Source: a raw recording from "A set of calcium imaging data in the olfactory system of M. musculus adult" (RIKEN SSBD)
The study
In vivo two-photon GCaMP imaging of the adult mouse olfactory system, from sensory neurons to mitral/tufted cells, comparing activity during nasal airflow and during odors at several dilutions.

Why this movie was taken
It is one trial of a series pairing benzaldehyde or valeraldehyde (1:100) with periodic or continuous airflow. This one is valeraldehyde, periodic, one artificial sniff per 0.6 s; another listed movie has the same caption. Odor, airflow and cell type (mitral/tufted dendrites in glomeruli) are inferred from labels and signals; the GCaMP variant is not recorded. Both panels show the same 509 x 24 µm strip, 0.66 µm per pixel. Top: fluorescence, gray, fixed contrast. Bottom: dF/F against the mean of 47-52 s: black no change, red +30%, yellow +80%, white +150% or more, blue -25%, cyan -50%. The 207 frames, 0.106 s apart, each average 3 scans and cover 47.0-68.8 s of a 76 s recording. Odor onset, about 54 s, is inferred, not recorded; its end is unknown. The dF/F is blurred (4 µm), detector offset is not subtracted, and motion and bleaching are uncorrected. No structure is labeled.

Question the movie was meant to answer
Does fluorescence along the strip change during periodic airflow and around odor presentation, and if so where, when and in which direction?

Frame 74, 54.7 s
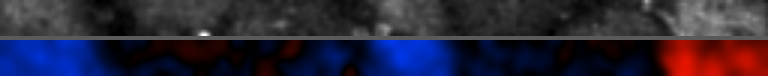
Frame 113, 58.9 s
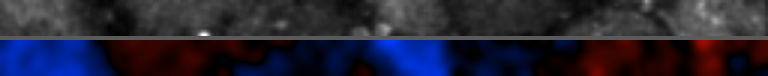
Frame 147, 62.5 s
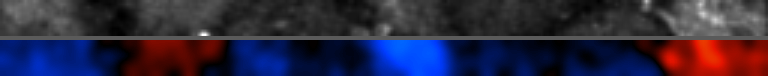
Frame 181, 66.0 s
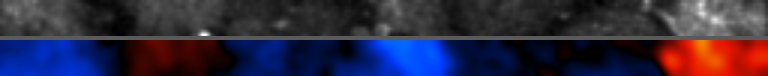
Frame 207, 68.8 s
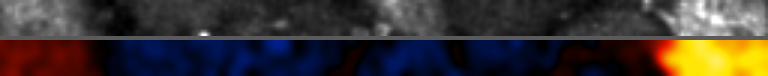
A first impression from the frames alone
Subglomerular compartments stay high between sniffs while the surrounding dendrites relax. Seen: a narrow column is hottest at 57.6, 58.1, 58.7 and 59.4 s, and stays raised at 60.7 s when flanking neuropil is near or below average. At 61.9 s it is again the only clearly positive part. At 63.7 and 64.4 s three separate spots, at the column and both margins, stay raised, but in the strong late frames (67.5-68.8 s) activity fills the glomerulus. The notes treat this territory as one unit. Inference: tufts of different mitral or tufted cells, or mixed cell types, may decay at different rates, so some cells hold calcium across the sniff while others are chopped by it. Local differences in baseline fluorescence could exaggerate this, since offset is not subtracted.

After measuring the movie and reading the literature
One strand in a glomerulus builds up slowly
Inside one odor-processing unit of one mouse's brain, a narrow bright strand responds relatively less than its neighbours at the first sniffs of an odor, gains over the next two or three seconds and then stays relatively higher between sniffs, in six of six recordings of the same spot.

First, what could not be tested: no labelling, z-stack, inert reference or raw file is available, and all six movies show the same glomerulus. Cause and cell identity are therefore inference, and axial movement is not excluded.

A glomerulus gathers the tufts of several mitral and tufted cells sharing one sensory input. Does this one act as a single unit?

Nearly. A bright, fixed column near its middle falls less between sniffs than same-row neighbours. In baseline-subtracted dF, its trough is 10-16% of its peak against about 0% in the flanks, in 6 of 6 odor sniffs; the upper part repeats in 5 of 5 other movies. It is still strongly cut by every sniff. The margin spots are not established: the right is weak, the left lies on the edge.

The proposed cause, different decay, is incomplete. The upper column's dF peak is 1.1 times the flank for three odor sniffs and about 1.7 times later. At identical flank fluorescence it is 0.25-0.71 F0 higher later than in the first two sniffs, in 6 of 6 movies; flank controls stay within 0.12, and the decoded colour panel agrees. It holds against either flank alone and ranks 2nd of 69 windows in every movie, behind its one-pixel neighbour. A static display nonlinearity cannot do this.

Several results cut against a broad claim. Residual variance exceeds the flank control for the upper column in five movies but not V37, and for the lower column it is often no larger than control. The lower column is weak in V39. Late troughs in continuous trials show no clear excess. A slow filter fitted here does not transfer to V37. Build-up does not recur when responses restart near 62 s. A spot outside the glomerulus also changes contrast at odor onset in 6 of 6 movies.

Two mechanisms remain. Slow accumulation in a thick process fits the growing troughs with steady swings in B35 and B36 and the absence of renewed build-up. Progressive firing of a sister cell fits the growing swings in the other four movies. I lean slightly to accumulation.

The nearest opened paper, PMC6597857, shows diverse timing among sister tufted somata; PMC5890244 shows it in spikes; PMC6175855 shows slower somatic than neuropil signals. What is left as new is the fixed slow-building strand within neuropil, in one glomerulus. The source paper was not found.

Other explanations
1) dF/F offset artefact (<5%): offset-free dF ratios and affine fits keep the column.
2) Gamma, saturation or another static nonlinearity (<5%): cannot make the column differ at the same flank level early versus late; colour panel agrees, +0.11 to +0.26 dF/F for column-top.
3) Motion: lateral <3%. Axial, odor-locked, about 8%, not excluded: a bright spot outside the glomerulus changes its local contrast at odor onset in 6/6 movies (e.g. 28.5 to 32.9 to 28.7 in V37). It rises where the column is low and could itself respond; another reference spot drifts in benzaldehyde trials (6.5 to 2.1 in B35). No inert structure or z-stack exists to settle it.
4) Calcium or indicator accumulation in a thick process (about 45%), see best explanation.
5) Sister mitral/tufted cell with different firing (about 33%), see best explanation.
6) Juxtaglomerular, glial or out-of-focus source (about 10%): expression line unknown, one plane.
7) First reader's simple faster/slower decay: insufficient for column-top, where a fast low-pass leaves 8.6% of 9.2% in the main movie; it does explain part of the lower column (5.5 to 3.4%) and right spot (3.9 to 2.1%).

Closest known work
Nearest: PMC6597857 (opened at matching passages): GCaMP6f two-photon with artificial inhalation; diverse latency and duration among sister tufted somata of one glomerulus. Same: temporal diversity inside one glomerulus. Differs: somata, inhalation-triggered averages; in the passages read glomerular neuropil is one signal.
PMC5890244 (opened): sister M72 cells fire with diverse timing; cites Dhawale 2010 and Kikuta 2013. Differs: spikes, no dendritic map.
PMC6175855 (opened): interneuron signals rise continually and may outlast the stimulus; mitral tau-off slower than neuropil. Differs: somata, 3-6 Hz, optogenetic input.
PMC6265328 (opened): intraglomerular microdomains in sensory axons, by odor tuning, not kinetics.
PMC8059884 (opened): facilitating and adapting glutamate across inhalations, between glomeruli.
PMC3610170 (opened): no within-glomerulus passage found.
PMC10448113 (abstract only): Xenopus.
Left as new: a fixed slow-building strand within glomerular neuropil, in one glomerulus.

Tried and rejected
Low-F0 exaggeration of dF/F: rejected, the column is among the brightest parts. Phase lag as evidence: rejected, row-scan order gives similar lags. Left spot as a compartment: rejected, edge position and inconsistent. Build-up at every response onset: rejected by the restart test; ratios are unreliable when flank dF is near zero (B35 first value 3.75; B34 scatter). Unexplained variance alone as proof: rejected, flank control can be as large (V37, lower column). Swing ratio at the first odor sniff in valeraldehyde is unreliable because the first response is prolonged. Slow weights in other glomeruli: not used, extremes are uncontrolled for dim edges. The gray panel seems to have a floor subtracted (slope 0.63, correlation 0.997 with decoded colour), so F0 units from it are inflated.
Projection and averaging: frames are single-plane means of 3 scans, about 2-um raw pixels, lightly smoothed. Averaging and beat with the 0.6 s cycle affect column and same-row flanks alike, so cannot make a site-specific change over seconds; blur dilutes rather than creates the column. A single plane cannot exclude out-of-focus mixing or axial shift. The excerpt omits 0-47 s and the final 7 s.

